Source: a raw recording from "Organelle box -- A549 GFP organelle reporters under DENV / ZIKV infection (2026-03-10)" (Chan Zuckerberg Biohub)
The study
Live A549 human lung adenocarcinoma cells, each well carrying one GFP-tagged organelle marker, were imaged in 3D every 6 h on a spinning-disk confocal in two uninfected wells, a Dengue-infected well and a Zika-infected well. No virus dose is given.

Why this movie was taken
It is one field from uninfected control well A3, one of 31 uninfected fields with this marker (wells A3 and B3), to set beside 16 Dengue and 15 Zika fields. Nobody chose it for what it shows. Left: GFP-tagged ACTB, marking the actin cytoskeleton, as a maximum projection that may not span the cells' whole depth (gamma 0.7, fixed contrast; the brightest parts can saturate). Right: label-free phase of the same field, one plane, reconstructed from brightfield. Machine-predicted nucleus and membrane channels are not shown. Only 4 frames, at 0, 6, 12 and 18 h after the first; filming began a few hours after virus was added to the infected wells. 0.353 µm per pixel. Cells can move, divide or detach unseen between frames. Bleaching, drift and focus are uncorrected; fields of one well may overlap and are not independent replicates.

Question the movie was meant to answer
What do the GFP-ACTB signal and the shape, number and arrangement of cells look like over 18 h without virus?

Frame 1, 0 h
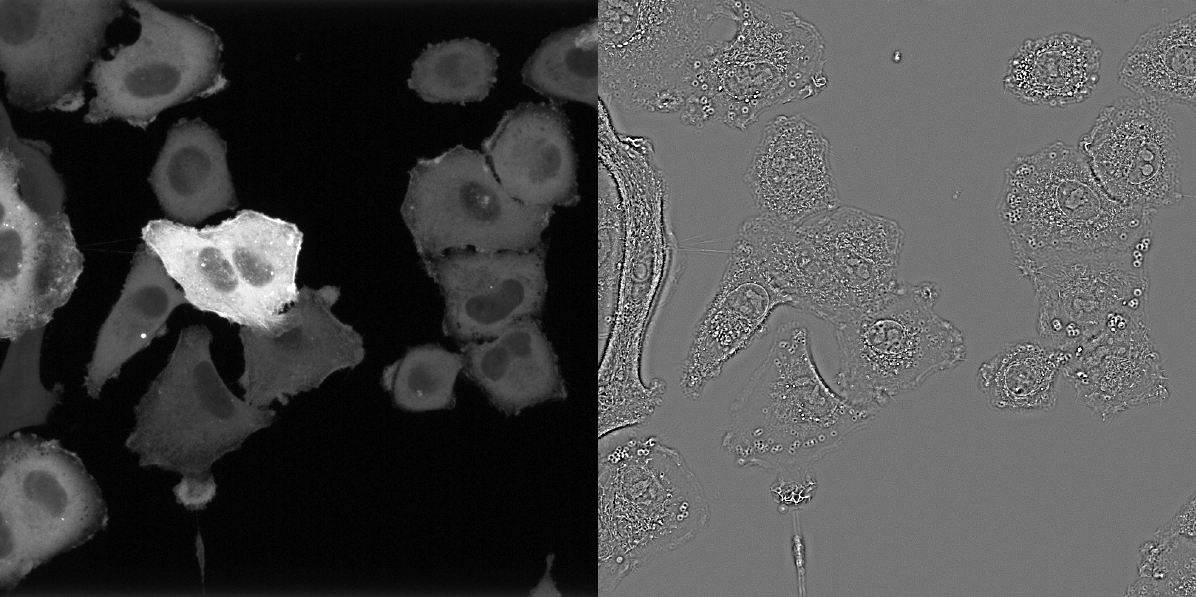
These A549 lung carcinoma cells spread and crawl by cycling β-actin between soluble monomers and filaments. In epithelial cells generally, filaments pushing at the margin extend lamellipodia and ruffles, myosin-driven contraction of cortex and bundles pulls the body along, and junctional actin holds neighbours together. GFP-ACTB reports both pools, so a diffuse glow is probably largely monomer and only brighter edges or fibres suggest filament enrichment. This uninfected field will show how much shape, contact, number and signal change over 18 h without virus, the baseline for the Dengue and Zika wells.

At the start the culture is subconfluent, with flat, well-spread cells in small islands and open substrate for migration and division. Most cells carry diffuse cytoplasmic GFP-ACTB with darker nuclei, consistent with the active export of actin from nuclei known from other work, and modest enrichment at ruffled edges. One cell is far brighter, with cortical bundles, puncta and two nuclei; it may be binucleate, or two tightly apposed daughters. Its brightness probably reflects higher tag expression rather than more total actin. Fine threads running from it toward a neighbour could be retraction fibres or intercellular bridges. No cell is clearly rounded for mitosis, and phase shows granular, vesicle-bearing cytoplasm without widespread blebbing or detachment.

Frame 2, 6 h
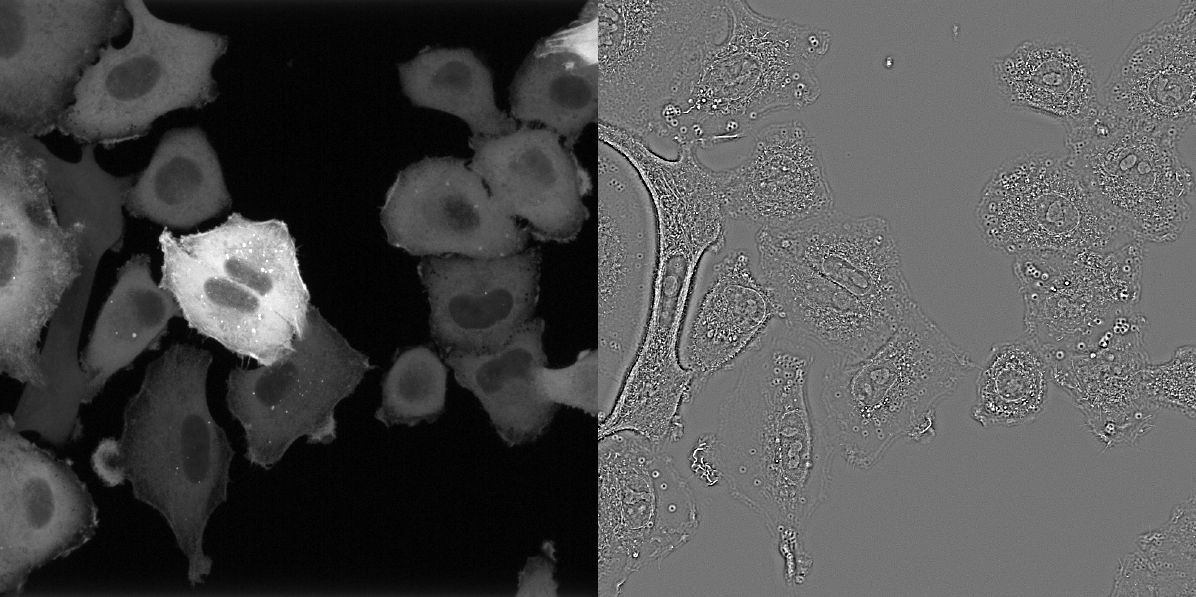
The cells remodel their margins and contacts over these 6 h without obvious loss, consistent with ordinary cycles of actin-driven protrusion and contractile retraction. The largest advance belongs to the dimmest cell, dense in phase and partly hidden by the large left-edge cell at 0 h: it has pushed roughly 20 µm into the open gap and now touches the cell above the bright unit. In the right-hand island, the upper isolated cell has extended a process to its neighbours, while the compact cell at the island's lower end has rounded its outline without shrinking. The lower dim cell has lengthened into a tapered tail; whether that tail leads or trails cannot be told at 6 h spacing. Brighter cells now enter from the right edge, so part of any change in cell number or signal here is migration.

The bright two-nucleus unit has turned and spread, from about 1,560 to 1,880 µm², keeping edge bundles and short fibres, but its long threads are gone. A partial seam running between its nuclei makes two apposed cells somewhat more likely than one binucleate cell. Its GFP-ACTB puncta are brighter rather than clearly more numerous, while the dim cell overlapping its lower edge shows more of them; endocytic actin, vesicles or tag aggregates could explain this, so puncta can increase without virus. Nuclei stay dark, and no mitotic rounding or widespread blebbing appears.

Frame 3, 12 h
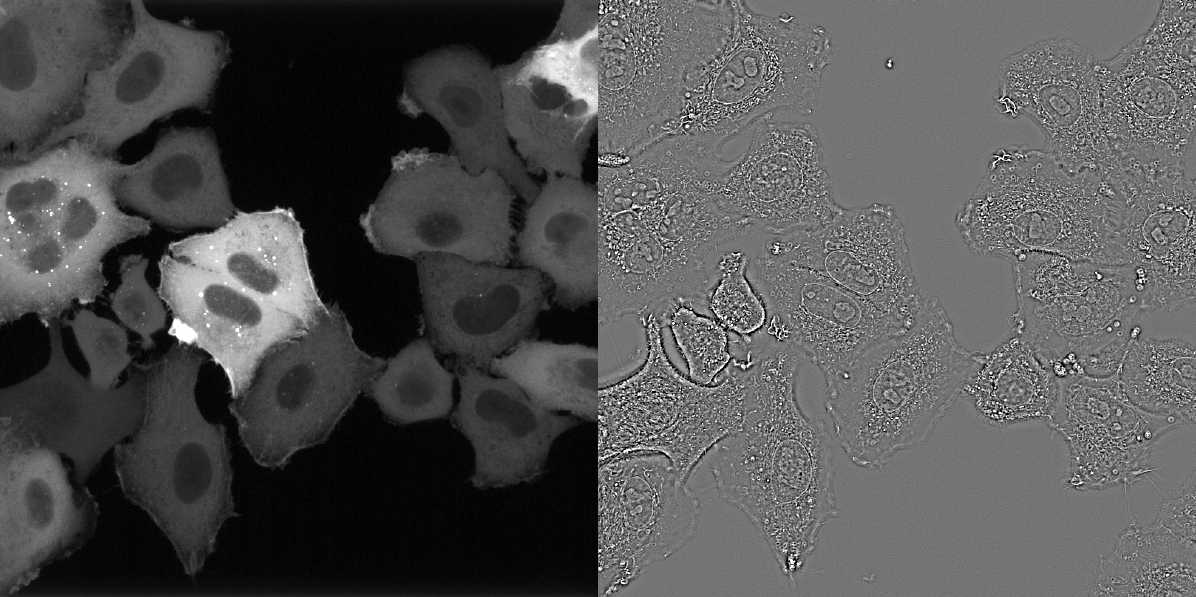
One cell has probably divided between frames: where a single tapered cell lay beside the bright unit at 6 h, two smaller cells with similar dim GFP-ACTB now sit side by side, each with a nucleus, thick and sharply outlined in phase as incompletely re-spread daughters would be. Mitosis itself was not captured, so migration of another cell into the gap remains possible. The dimmest cell has left its place against the upper cell; a cell of the same faint, even signal and dense phase texture now spreads below the two small cells and reaches the lower tapered cell, so it is probably the same cell crawling on.

The seam through the bright unit now runs between the nuclei to notches at the margin, and phase shows a matching boundary, strengthening the case for two apposed cells. An intense patch on its edge could be a collapsed ruffle or actin-rich debris.

The large left-edge cell, more fully in view, holds several nuclei or lobes among bright puncta. Failed cytokinesis or cell fusion could produce this, and its onset is unknown, but virus is not required.

The compact cell at the lower end of the right island has spread by about a third and now links it to the central group, while finger-like contacts join two cells above, consistent with actin-supported junctions forming as the cells meet.

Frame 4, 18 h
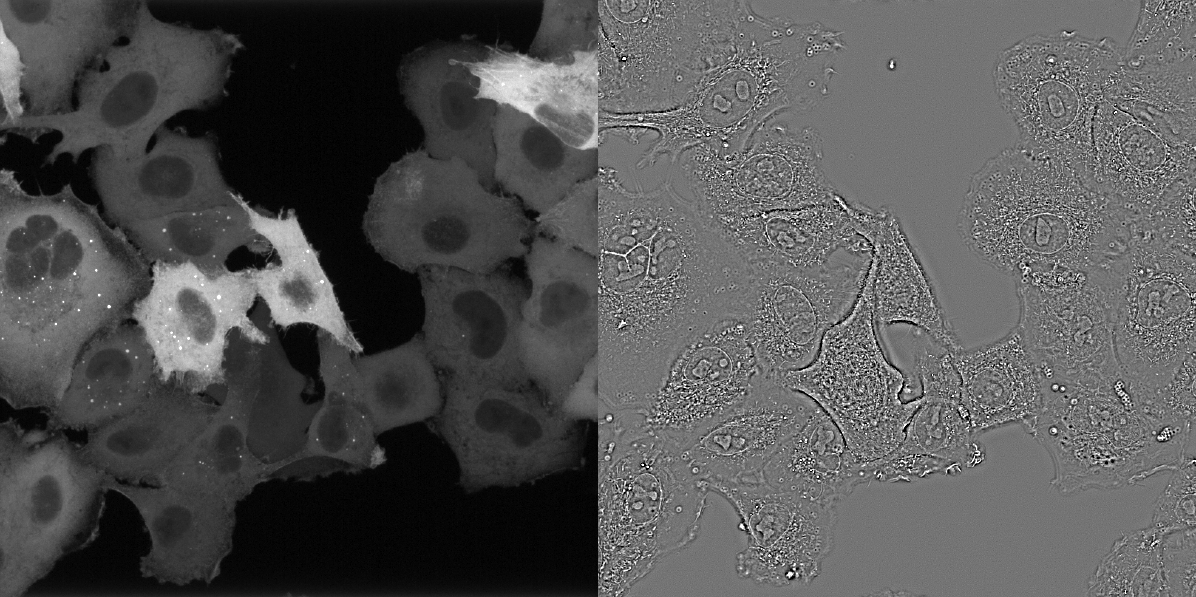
The bright unit has come apart into two cells, each with one nucleus and joined only by a narrow neck no richer in GFP-ACTB than the cell bodies, so the two-cell reading was right and binucleation can be dropped. Only one member has contracted: the one on the open side has narrowed from about 1,050 to 750 µm² and drawn out pointed ends, while its partner has kept or slightly enlarged its area, about 1,180 µm², with a spiky margin. A very dim cell, dense in phase, now fills the cleft between them and overlaps the neck. It is probably the dim cell last seen below the two small cells, gone from there and roughly 70 µm away; whether it pushed the pair apart or entered an opening gap cannot be told. The intense edge patch is gone.

The two small cells are no longer seen as compact bodies. Dim, puncta-bearing cells now spread nearby, one above the bright pair and one below, could be them, which would fit daughters re-spreading after division. In the lower centre, four nuclei now occupy the area where two cells, the lower tapered one and its neighbour under the bright unit, lay at 12 h. Two of the four lie among puncta like that neighbour's, and all have similarly dim GFP-ACTB. Two more unseen divisions are the simplest explanation, though migration is not excluded. The central and right islands remain linked.

The large left cell has flattened, its nuclei or lobes now tightly clustered, and looks viable. Bright fibre-bearing cells enter at the edges, biasing any field-wide GFP average. Without virus, then, reshaping, puncta, separation and multinucleation all occur, with no widespread blebbing or loss.

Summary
These A549 cells spread, crawl and form contacts by cycling actin between monomers and filaments. GFP-ACTB reports both pools, so most cells show a diffuse glow, with modest enrichment at ruffles and contacts. At 0 h the cells formed flat, separate islands. By 6 h their margins had been remodelled, a very dim cell had pushed into the gap at the left, and the bright two-nucleus unit had lost its long threads and gained brighter puncta. By 12 h a seam divided that unit, two small cells occupied the place of one tapered cell, probably after an unseen division, and the right island had linked to the central group. At 18 h the bright unit had separated into two cells joined by a narrow neck, one of them contracted, with a very dim, phase-dense cell in the cleft between them. Leaving that dim cell out, the central group rose from six nuclei at 0 and 6 h to seven at 12 h and about nine at 18 h, most simply through three unseen divisions, though migration is not excluded. Nuclei stayed darker than cytoplasm, and no widespread rounding, blebbing or detachment appeared.

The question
This movie partly answers it. Without virus, GFP-ACTB stays mostly diffuse, with edge enrichment, occasional bundles, large expression differences between cells, and puncta in more cells by 18 h. Cells remain spread but reshape at every interval, and the open islands of 0 h become a more connected, more populated culture: cells cover about 46% of the field at 0 h and 70% at 18 h. The rise in the central group is no faster than expected from a doubling time of about 22 h for A549 (PMC1368995). Individual contraction, as in one of the bright pair at 18 h, and multinucleation therefore need no infection. The movie cannot give a division rate, death rate or filament content: cells cross the edges, 6 h gaps hide events, and intensity mixes tag level with cell thickness. One field also cannot define the control range or show an infection difference; three other uninfected fields do contain rounded mitotic cells, and one has a bright pair that separates in the same way.

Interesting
1. The large left cell holds several separated nuclei or lobes at 12 h, packed into a rosette by 18 h. Microtubule motors may gather nuclei after failed cytokinesis or fusion. Clustering is fairly certain; its cause is not. Faster imaging with nuclear and membrane markers, then dynein inhibition, would test this.

2. GFP-ACTB puncta appear in more dim cells around the bright pair and large left cell by 18 h, though not in greater number within those bright cells. They could be endocytic actin, tag aggregates, or material taken from bright neighbours. Their spread is moderately certain; transfer is speculative. Phalloidin and lysosome staining, plus co-culture with untagged cells, would separate these.

3. A very dim but phase-dense cell lies at the left at 0 and 6 h, spreads below the two small cells at 12 h, and fills the cleft between the bright pair at 18 h, roughly 70 µm further on. It is probably one motile, low-expressing cell; identity is moderately supported, because at each later frame it has left its old place. Whether it forces the pair apart is unknown. Imaging every 10 minutes would settle both, and total-actin staining afterwards would test whether low tag expression goes with motility.

